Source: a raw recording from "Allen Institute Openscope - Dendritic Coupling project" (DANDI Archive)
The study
Awake, head-fixed mice, free to run on a wheel, watch Gabor-patch sequences or natural movies, first habitual and later with pattern violations, while two depths of a visual cortical area are imaged at once. It asks whether coupling between apical dendrites and cell bodies of pyramidal neurons depends on how well visual input matches predictions.

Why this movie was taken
It is one excerpt of many recordings, not chosen for its content, and may be uneventful. Male mouse 656228 (Cux2-CreERT2;Camk2a-tTA;Ai93, 105 days old), posteromedial visual area; layer 2/3 pyramidal neurons express GCaMP6f (brighter when calcium rises with activity). Left: nominal depth 44 µm, aimed at apical dendrites (may include upper somata). Right: 142 µm, aimed at cell bodies. Bright cells can ghost at the same spot in the other panel. Two-photon, 9.5 Hz, 3 raw frames averaged per frame (about 0.3 s), 0 to 50.12 s; motion-corrected and denoised by the authors; fixed contrast set separately per panel. Scale not recorded. Movies: 'worms' reversed then forward 0.8–9.8 s; 'flower' reversed then forward 10.8–19.8 s; 'Touch of Evil' reversed then forward 20.8–29.8 s, forward then reversed 30.8–39.8 s; 'flower' reversed 40.8–49.8 s; 1 s blanks between. Running speed 0 throughout.

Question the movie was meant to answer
Does activity at either depth change over the clip, where, and with any relation to the movies, reversals or the other plane?

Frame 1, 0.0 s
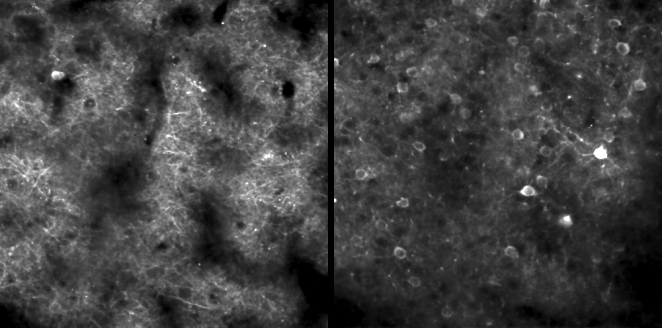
Layer 2/3 pyramidal neurons in posteromedial visual cortex are sampled here at two levels of their input-output pathway. Their apical tufts branch near the pia, where feedback and other long-range axons are known to contact them, while their somata and basal dendrites lie deeper and receive more of the local and feedforward drive. Spikes open voltage-gated calcium channels at the soma and can back-propagate; synaptic NMDA receptors and local dendritic spikes can also load dendrites with calcium. GCaMP6f reports all these sources, so the test is whether the two compartments brighten together as natural movies run forward or reversed.

The mouse is still, and the first movie has not begun. At the shallow depth, fine processes form a dense felt, interrupted by dark areas that are probably vessels and their shadows; one beaded stretch and one compact, soma-like body stand out. At the deeper level, most somata are dim rings because the indicator is largely excluded from nuclei, consistent with low calcium. Three are much brighter, one with its dendrites lit along much of their length. That cell may be firing, or may simply hold more indicator or have a filled nucleus; one frame cannot separate these.

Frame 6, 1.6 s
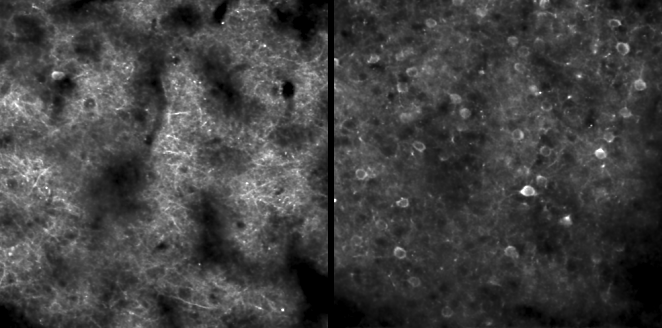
The brightest deep neuron is recovering from a burst of activity, probably action potentials fired just before or as the clip began. Its dendrites lose about two thirds of their excess signal by 0.6 s and most of it by 0.9 s, while its soma declines more slowly and regains a dimmer centre by 1.6 s. This settles the earlier ambiguity: much of its brightness was a calcium transient. Thin dendrites usually clear calcium faster because of their high surface-to-volume ratio, though display saturation exaggerates the soma's persistence. The decay began in the blank, so the movie did not start it. A second bright neuron also dims, within about 0.9 s, so it too was probably recovering. Only the third barely changes, which fits high indicator content or sustained calcium.

Near the pia, the beaded process fades over the same steps as the first cell's dendrites and is nearly at baseline by 0.6 s. It lies away from that soma, so it is not a ghost and could be part of its apical tuft, though one shared decay is weak evidence. The soma-like body dims more gradually. One other deep soma brightens briefly around movie onset, as does a shallow punctum, but there is no population-wide onset response at either depth.

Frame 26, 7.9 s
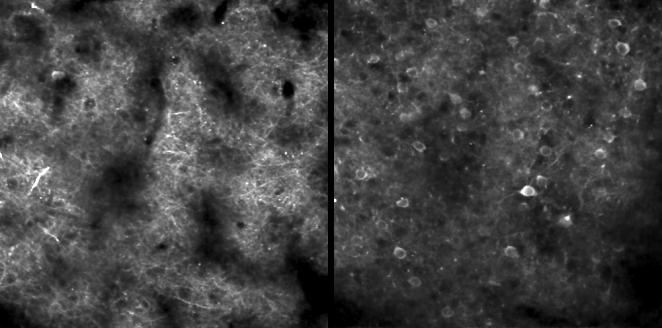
A shallow dendrite undergoes two discrete calcium events during the 'worms' movie. Its thick segment is lit at 3.5–4.1 s, near baseline by 4.4 s, and lit again at 7.9 s. A shorter piece, pieces at the field edge and a small deep neurite brighten with it both times, so these are probably branches of one cell crossing both planes. Back-propagating bursts or dendritic spikes could fill them together; a single active synapse would be more local. A deep soma cut by the field edge rises by about a third with the first event but stays at baseline at 7.9 s. It may be the parent, with the second event confined to dendrites, or a different cell that was co-active once. At 7.9 s a long process at another margin also lights up, probably from a different cell.

A second shallow group flashes at 4.1 s, one step after the first dendrite: separated segments around a compact spot, with a short, laterally offset deep process. It is almost gone by 4.7 s and is probably another cell's tuft.

If the movie turns round at its midpoint, the scene at 3.8 s would return near 6.8 s, when both tufts are quiet, so simple scene-locking is unsupported.

Below, the soma that began brightest fades to a ring by 3.8 s as its calcium clears. The persistently bright soma shows no dendritic transient. Most other cells stay quiet.

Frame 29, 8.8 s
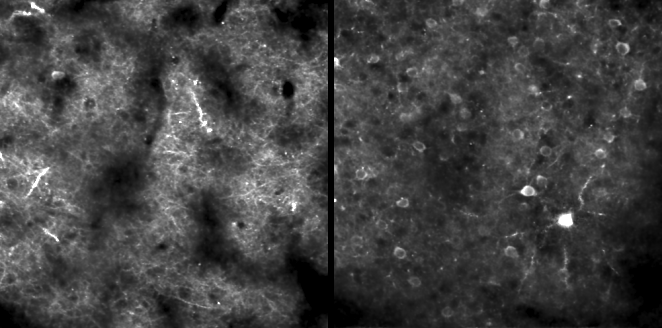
A deep neuron beside the persistently bright soma fires a strong event, probably an action-potential burst, and calcium rises through its dendrites too. Its soma is already slightly raised at 7.9–8.2 s; at 8.5 s soma and several radiating basal or oblique dendrites light up together, and they reach their peak at 8.8 s. Its bright neighbour does not follow, so this is no population-wide wave.

Near the pia, a beaded process and a small patch farther off light up in the same 0.3 s step as these dendrites. They lie away from the soma's position, which argues against simple ghosting. They may be this cell's apical tuft, invaded by back-propagating spikes or generating its own, but neither the connection nor the order is resolved.

Activity is not confined to this cell. The edge soma, silent at 7.9 s, rises at 8.5 s and more at 8.8 s, when the thick shallow dendrite, having dimmed, relights; this time both compartments are active. The long process at the other margin stays lit from 7.9 to 8.8 s, beginning before the edge soma. Several separate cells are therefore active about 7–8 s after movie onset, too late for an onset response and before the movie ends.

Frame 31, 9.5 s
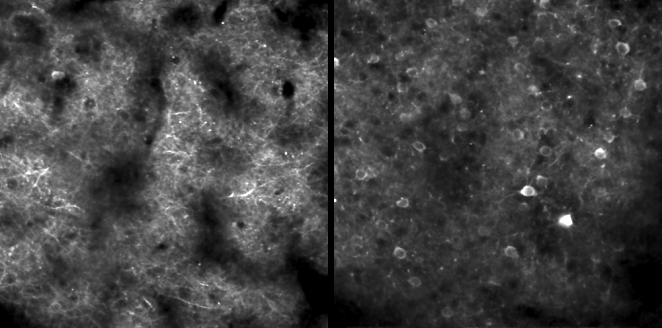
The deep neuron's burst is over, and its dendrites are clearing calcium well ahead of its soma. The radiating branches are much dimmer by 9.1 s and almost lost by 9.5 s, while the saturated area of the soma is only beginning to shrink. The beaded shallow process and the distant patch also collapse by 9.1–9.5 s. Having risen and fallen nearly together with the deep dendrites, they are somewhat better candidates for this cell's tuft, though one shared event is not proof. The thick shallow dendrite and the edge soma also fade.

At 9.5 s the neuron that was recovering when the clip began, since then a dim ring, brightens again, probably from spiking. In the same 0.3 s step a branched shallow process, a set of finer branches around the thick dendrite and several separated pieces begin to rise. They are laterally offset from that soma and so unlikely to be its ghost. One of them is the beaded process that faded with this cell's dendrites at the start, so a shared event has now been seen a second time and the pieces are plausibly one tuft. The movie is still running, so this is not a response to its end.

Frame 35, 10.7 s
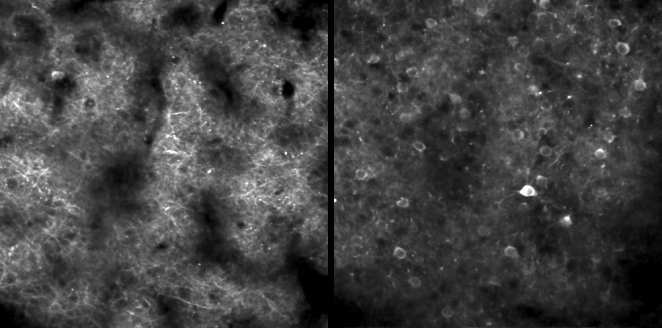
The deep neuron that began brightening at 9.5 s completes a short calcium event, probably a spike burst. Its soma peaks at 9.8 s with a beaded neurite lit beside it, then falls most of the way back by 10.7 s. Near the pia the branched process and at least six separated segments, some far across the field, follow the same course, peaking at 9.8 s and mostly gone by 10.4–10.7 s. The beaded process that was bright with this cell at the start of the clip is among them. Shared rise, peak and fall favour one extensive tuft crossing the shallow plane repeatedly, filled by back-propagating spikes or a tuft-wide event, with this soma as its likely parent; timing alone does not trace the connection. The movie ends about then, but the rise had already begun, so image offset did not start it.

The neuron that burst at 8.5 s now leaves saturation and dims through 10.7 s, well after its dendrites, consistent with slower somatic calcium clearance. Its persistently bright neighbour instead brightens modestly during the blank, so indicator content alone does not explain its signal; calcium also varies there. Near the pia, activity subsides to mostly baseline before the next movie.

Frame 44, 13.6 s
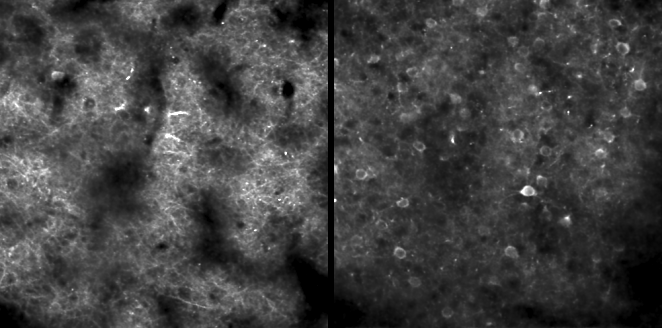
A group of shallow dendrites loads with calcium together about 2–2.5 s into 'flower', after a quiet start with no population onset response. Between 12.6 and 13.2 s, several separated segments around a compact, triangular spot light up strongly, and they remain bright at 13.6 s. This is the group that flashed at 4.1 s during 'worms', and the short deep process brightens with it again, so the pairing has now recurred. It lies away from all the shallow segments and so is unlikely to be their ghost. The repeated co-activation suggests one cell whose apical tuft crosses the shallow plane several times. Activation of so many branches favours back-propagating spikes or a widespread dendritic event over a single local synapse, though calcium alone cannot separate them.

Beads beside a ring-like deep soma also brighten weakly, but no deep soma shows a comparably strong rise. The parent may lie between the planes, below the deep one or outside the field. The event here lasts longer than the first and comes in a different movie, so it is not tied to one scene.

Meanwhile, both previously bright neighbouring somata have dimmed by 13.6 s, consistent with continuing calcium clearance.

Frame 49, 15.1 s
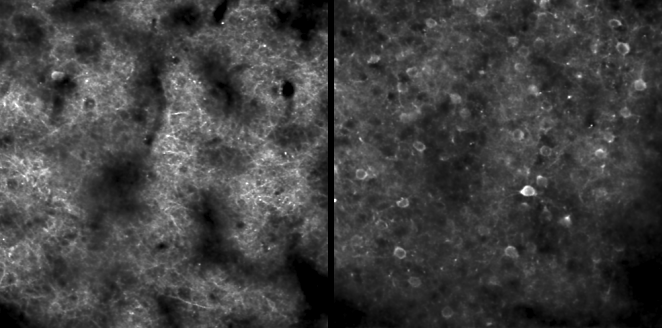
The shallow dendritic group finishes its event and clears its calcium as a unit. All the separated segments and the triangular spot drop sharply by 13.9 s. The spot and outlying pieces are almost lost by 14.2 s, while two segments keep a faint plateau through 15.1 s, probably resting indicator or residual calcium in thicker branches. A shared rise and fall strengthens the single-tuft reading, and the absence of renewed brightening argues against continued strong drive.

The short deep process falls over the same steps, so it remains a candidate part of that cell, but still no strongly active soma accompanies it. A separate beaded deep neurite outlasts it slightly, staying bright at 13.9 s before fading, and one ring-like soma dims modestly.

The persistently bright soma changes little. With 'flower' still running and its expected midpoint near 15.3 s, this decay needs neither image offset nor a direction change; both depths simply return toward baseline.

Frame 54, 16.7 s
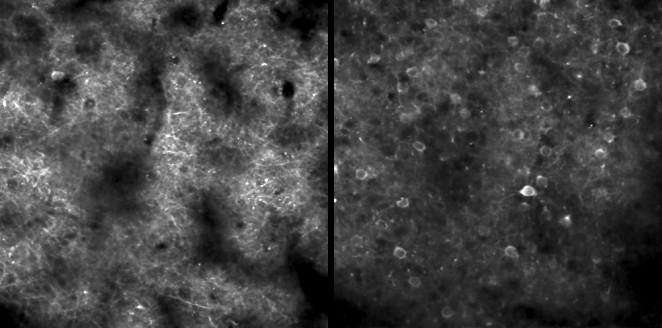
The 'flower' movie probably switches from reversed to forward near 15.3 s, yet neither depth shows a population-wide response over the next 1.4 s. The shallow felt stays near its earlier level, the tuft that was active at 13.6 s does not reactivate, and deep somata remain mostly dim rings. A brief, sparse response could still be missed here, and a single direction change says little about prediction coding.

The clearest change is at 16.4–16.7 s, when about ten small shallow spots, scattered from one side of the field to the other, brighten in the same steps. Each alone could be a spine or short dendritic stretch loaded by local input, but their synchrony suggests branches of one tuft cut nearly end-on, or several cells sharing a brief drive. A small deep structure at the field edge, which has been intermittently bright since 12.6 s, peaks at the same time; a whole soma is not visible there, so it cannot be named as the parent. The event comes more than 1 s after the expected switch, and one coincidence is not enough to assign it.

The persistently bright soma stays bright without a clear transient.

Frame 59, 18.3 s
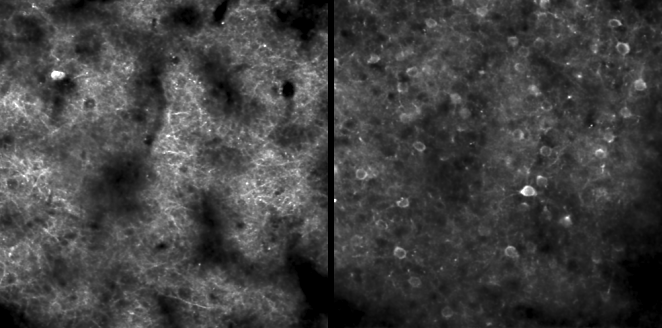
The compact, soma-like body near the pia gradually loads with calcium during the presumed forward half of 'flower'. It brightens in steps from about 16.7 s, approaches its maximum by 18.0 s and holds at 18.3 s. GCaMP6f usually rises quickly after a single burst, so a climb lasting more than a second suggests continued or accumulating spiking, though slower calcium entry is possible. No bright deep soma lies at the matching spot, which argues against ghosting. It is probably an upper layer 2/3 soma caught in the shallow plane, so its signal should not be counted as apical-tuft activity. A short process just beside it brightens slightly over the same steps and could be one of its dendrites.

The scattered small shallow spots, bright at 16.7 s, are largely gone by 17.0–17.3 s, consistent with brief dendritic calcium. Deep somata stay nearly unchanged and the persistent one remains bright. The upper cell's rise starts roughly 1.4 s after the expected direction change, too late and isolated to assign to it.

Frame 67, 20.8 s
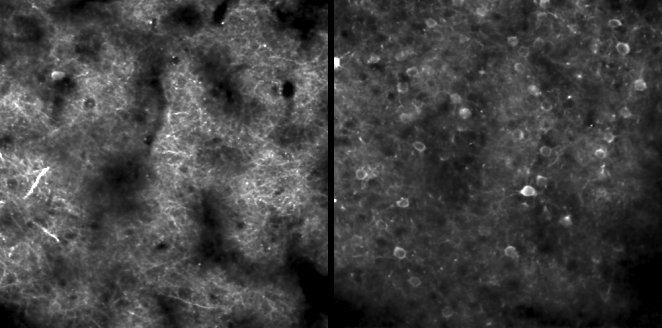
A deep neuron cut by the field edge and the shallow group with the thick segment load with calcium twice. The soma is up at 18.9 s, both are bright at 19.2 s, and both decline almost to baseline by 20.2 s. The soma then rises again at 20.5 s, while the dendrites are still near baseline, and both surge at 20.8 s. In each cycle the soma leads by about one 0.3 s step, which fits spike bursts that build until they invade the tuft, although dendritic spikes could contribute. The separate position argues against ghosting. These are the dendrite and soma active during 'worms', so they remain a soma-tuft candidate, but the dendrite also lit at 7.9 s without this soma, and a small deep neurite follows the dendrite more faithfully.

The first event comes about 8 s into 'flower', much as in 'worms', and the long process at the other margin again flashes first, weakly, at 18.6 s. The second begins in the blank at 20.5 s, before 'Touch of Evil', so movie onset did not start it.

The upper soma gradually clears its calcium. A small deep neurite flashes at 19.9–20.2 s, and another deep soma, already rising in the blank, fills by 20.8 s. Most others stay quiet.

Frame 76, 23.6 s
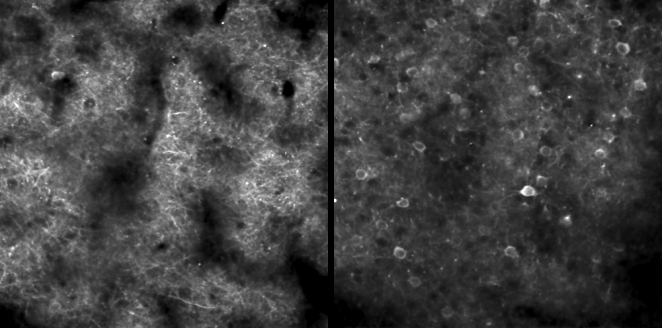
The cells that were active around the onset of 'Touch of Evil' now clear their calcium, and no population response follows at either depth over the first 2.8 s of the movie. In the shallow dendritic group, the thick segment is still strongly lit at 21.4 s, drops by 21.7 s and then approaches baseline through 23.6 s. The thinner branch has lost about 40% of its rise by 21.4 s and clears sooner. Faster clearance from a higher surface-to-volume ratio could explain this, but so could a smaller initial load, and display saturation hides the thick segment's early decay.

The edge soma falls with them to near baseline at 22.1 s, then rises again by about half at 22.4–22.7 s while the dendrites simply continue to decay. The tissue does not shift as it brightens, so this is probably a separate burst of spikes that did not measurably load the tuft. Failure of weak or low-frequency spiking to reach the tuft is common in layer 5 cells of visual cortex, where about 40% of somatic events attenuate on the way (PMC6974354). It is also what would be seen if the soma and this tuft belong to different cells.

The other deep soma active at onset is a dim ring again by 21.4 s. The persistent soma and the upper soma change little.

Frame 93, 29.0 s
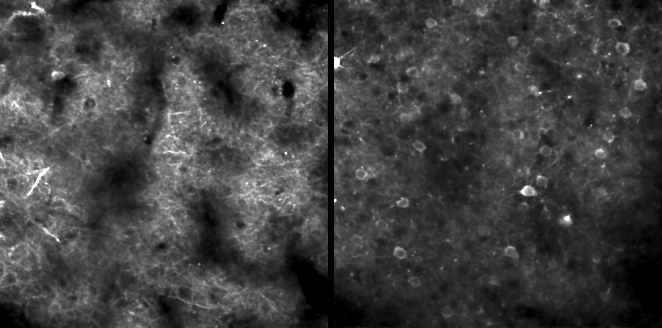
The neuron at the field edge probably fires its strongest burst of the clip so far, late in the presumed forward half of 'Touch of Evil'. Its soma starts to rise at 28.4 s and is strongly lit at 28.7 s; by 29.0 s it is largely saturated, calcium fills a dendrite radiating from it, and near the pia the thick segment and its companion branches peak. The soma again leads the shallow dendrites by about one step, as spikes building to a burst would. The long process at the other margin lights up at 28.4 s. This is the third successive movie in which that process and the edge soma fire about 8 s after onset.

At 27.1–27.4 s, by contrast, the thick segment and a shorter piece brighten and subside by 28.1 s while the edge soma stays at baseline. That may be dendritic activity without somatic spiking, or a tuft whose true parent is a different cell.

At 26.2–26.5 s the tuft around the compact spot and its short deep process fire more weakly than during 'flower', and a separate cluster of deep neurites, rising since about 25.5 s, peaks with them. Neither depth shows a population response at the expected direction change near 25.3 s. By 29.0 s a compact deep soma beside the persistent one also brightens modestly; the movie is still running.

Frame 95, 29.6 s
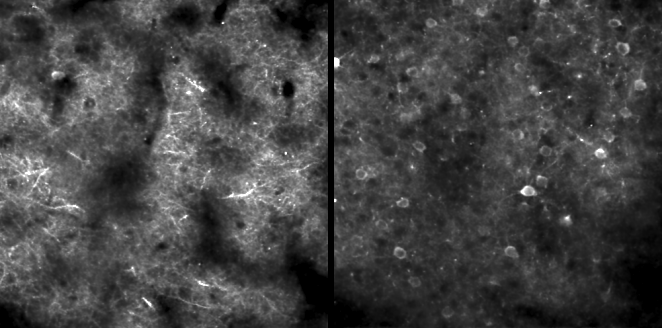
The deep neuron that fired at the start of the clip and again at 9.5–9.8 s fires once more, and its candidate tuft fills with calcium across much of the shallow field. Between 29.3 and 29.6 s the same branched process, beaded process and scattered pieces that lit together at 9.8 s brighten again, with the beaded process already rising at 29.3 s. Recurrence of the same widely separated pieces makes one extensive tuft crossing the plane repeatedly more likely than several cells sharing input.

Below, the ring-like soma and the beaded neurite beside it brighten in the same step, probably from a spike burst. The shallow signals are about as strong as at 9.8 s although the soma reaches a lower level, so tuft calcium is not a simple copy of the somatic signal; dendritic spikes could boost it.

The edge cell's dendrite and its candidate tuft dim while its soma stays partly saturated, and the compact soma also dims. The new activity precedes the nominal movie end at 29.8 s, so image offset did not start it; the 9.5–9.8 s event fell at nearly the same time in its movie.

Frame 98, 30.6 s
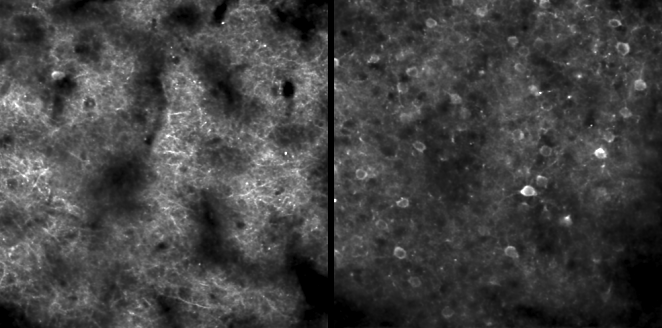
The shallow dendrites that activated together just before the end of 'Touch of Evil' clear their calcium during the blank. Most are still lit at 29.9 s, fall sharply by 30.3 s and are near baseline by 30.6 s. Their similar time courses fit one brief event in one extensive tuft. The edge cell's earlier-activated thick segment fades ahead of the others, and its soma finally leaves saturation, dimming by 30.3 s.

The deep soma that joined with a beaded neurite behaves differently: it dips slightly at 29.9 s and then brightens again to a higher level at 30.6 s while the neurite and shallow dendrites fade. A renewed rise is not what slow clearance alone would give, so the soma probably keeps spiking at a rate that loads the distal dendrites weakly. At 9.8 s the same soma and dendrites fell together, so the coupling of this candidate pair varies between events. Otherwise, neither depth shows a population response to image offset.

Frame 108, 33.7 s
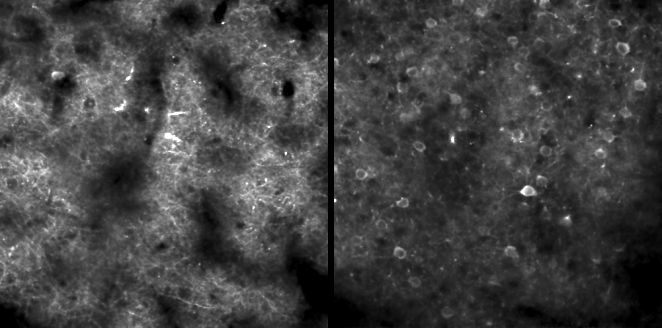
A shallow dendritic group loads strongly with calcium at 33.4–33.7 s. Separated segments around a small spot light up with the short, laterally offset deep process, repeating the partnership seen at 4.1 s, 13.2 s and, more weakly, 26.2–26.5 s. This recurrence favours one cell crossing both planes, with back-propagating spikes or a widespread tuft event filling its branches. No deep soma rises comparably. The deep process could be an apical trunk from a soma below 142 µm, or a basal branch if the soma lies between planes.

The event comes about 2.6–2.9 s after nominal onset, so it is not an onset response. The group has now fired in all three movie titles, which argues against locking to a single scene. Its strong events fall 2–3.5 s after onset but skip several presentations, so a link to elapsed time is only a hint.

The upper soma brightens again at 31.5 s, with its neighbouring process, and fades by 32.2 s; they probably belong to one cell. The deep soma left bright at 30.6 s holds a raised level with a small second rise at 31.5 s, then clears toward a dim ring by 32.8 s.

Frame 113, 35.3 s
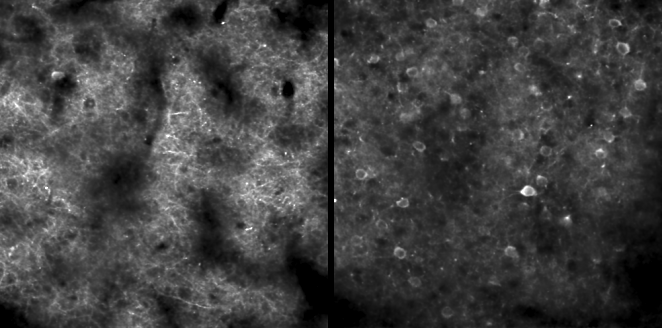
The dendritic group that loaded at 33.7 s now clears its calcium as a unit, which again points to one brief event across many branches of probably a single tuft. Its segments and the small spot drop sharply by 34.0 s and are mostly near resting level by 34.4 s. The thickest patch lingers slightly, and the short straight segment keeps a faint plateau, much as after the 'flower' event. The short deep process fades over the same steps, strengthening their pairing. Beads beside a ring-like deep soma also dim by 34.0 s; they have joined the group's strong events, but too weakly to identify that soma as the parent.

A separate short shallow dendrite lights up from 34.7 s, peaks at 35.0 s and begins fading by 35.3 s. It could reflect local synaptic or dendritic activity, or a branch of an out-of-view cell. The edge soma also rises modestly at 35.0 s, far from this dendrite and without its own candidate tuft, so the two are probably unrelated. Both rises precede the presumed reversal near 35.3 s, so that change did not start them. The persistent soma and most other deep cells stay steady.

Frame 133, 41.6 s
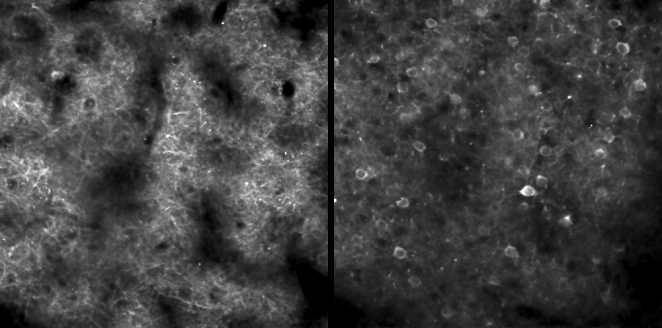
The edge neuron fires twice around the end of 'Touch of Evil', and only the second event is accompanied by the thick shallow dendrite. Its cut-off soma rises from 38.5 s, peaks at 39.4 s and is almost clear by 40.0 s, yet every shallow segment of its candidate tuft stays within a few percent of baseline throughout. At 40.3 s the soma rises again, and at 40.7 s it and the thick segment, a shorter piece and margin pieces light up strongly; all are near baseline by 41.6 s. So equally bright somatic events can occur with or without the tuft. A low-frequency spike train that fails to invade the tuft would do this, as reported in layer 5 cells (PMC6974354), but so would a tuft belonging to another, often co-active neuron. The second event begins in the blank before the nominal onset at 40.8 s, so that onset did not start it.

The long process at the other margin lights at 38.5–39.1 s, just ahead of the somatic peak. For the fourth movie in a row it and the edge soma fire about 8 s after onset, here late in the presumed reversed half, so a shared scene is an unlikely cause. Another deep neurite flashes at 39.4 s.

Neither depth shows a population response to the presumed reversal near 35.3 s.

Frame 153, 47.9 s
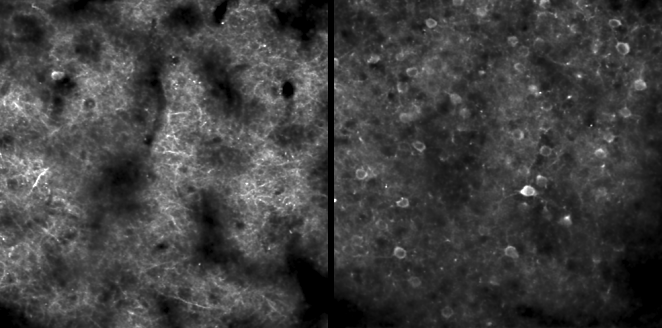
A deep soma near the field margin, a dim ring through 42.9 s, probably fires a strong spike burst about 2.4 s into 'flower'. It rises at 43.2 s and is saturated by 43.5–43.8 s with a thin neurite lit beside it. Two short shallow segments, laterally offset and so unlikely to be its ghost, rise one or two steps later and peak at 44.1 s; a fainter, blurred patch directly over the soma probably is its ghost. The segments have partly faded by 45.4 s and are near baseline by 46.3 s, while the soma stays bright at 46.0 s and returns to a ring by 47.9 s. One joint event with slower somatic clearance makes this a plausible soma-tuft pair, but does not prove it.

From 47.3 to 48.2 s the familiar thick shallow dendrite loads with calcium, peaking at 47.6 s. The edge soma stays at baseline in every frame, as it did at 7.9 and 27.1 s. In layer 5 cells nearly every tuft event is also seen at the soma (PMC6974354), so either this is unusually isolated dendritic activity or the dendrite's real parent is another, unseen soma.

The tuft with the short deep process, active early in the first 'flower', stays at baseline throughout this early part of the second. Neither population responds as a whole.

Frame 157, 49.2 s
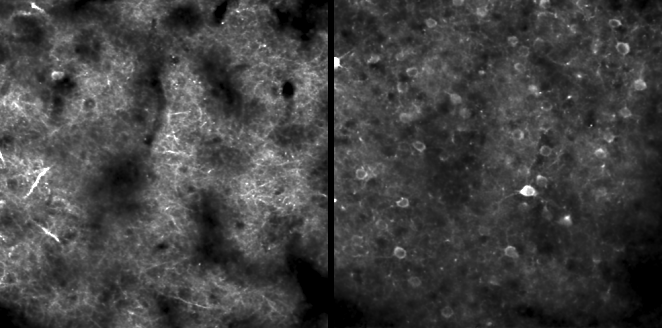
The neuron at the field edge probably fires another strong burst late in the second 'flower' presentation, and calcium again fills the thick shallow dendrite. Its cut-off soma starts to rise at 48.5 s and is clearly bright at 48.9 s, while the dendrite is still low after its own event at 47.6 s. By 49.2 s the soma is largely saturated with a dendrite lit beside it, and the thick segment, a second segment and pieces at the nearby margin light up together. The soma led the dendrite in the same way at 18.9, 20.5 and 28.4 s. Back-propagation takes milliseconds, so this lag of one or two 0.3 s steps would fit a few early spikes followed by a burst or a widespread tuft spike.

The long process at the far margin lights at 48.5 s and is fading at 49.2 s. It and the edge soma have now fired about 8 s after onset in all five presentations, whether the movie was running forward or, as here, reversed. That makes a link to elapsed time in the movie, or an intrinsic rhythm that happens to match the 10 s cycle, more likely than a response to any scene.

The persistent soma brightens slightly. All this precedes the nominal movie end at 49.8 s, and neither population responds as a whole.

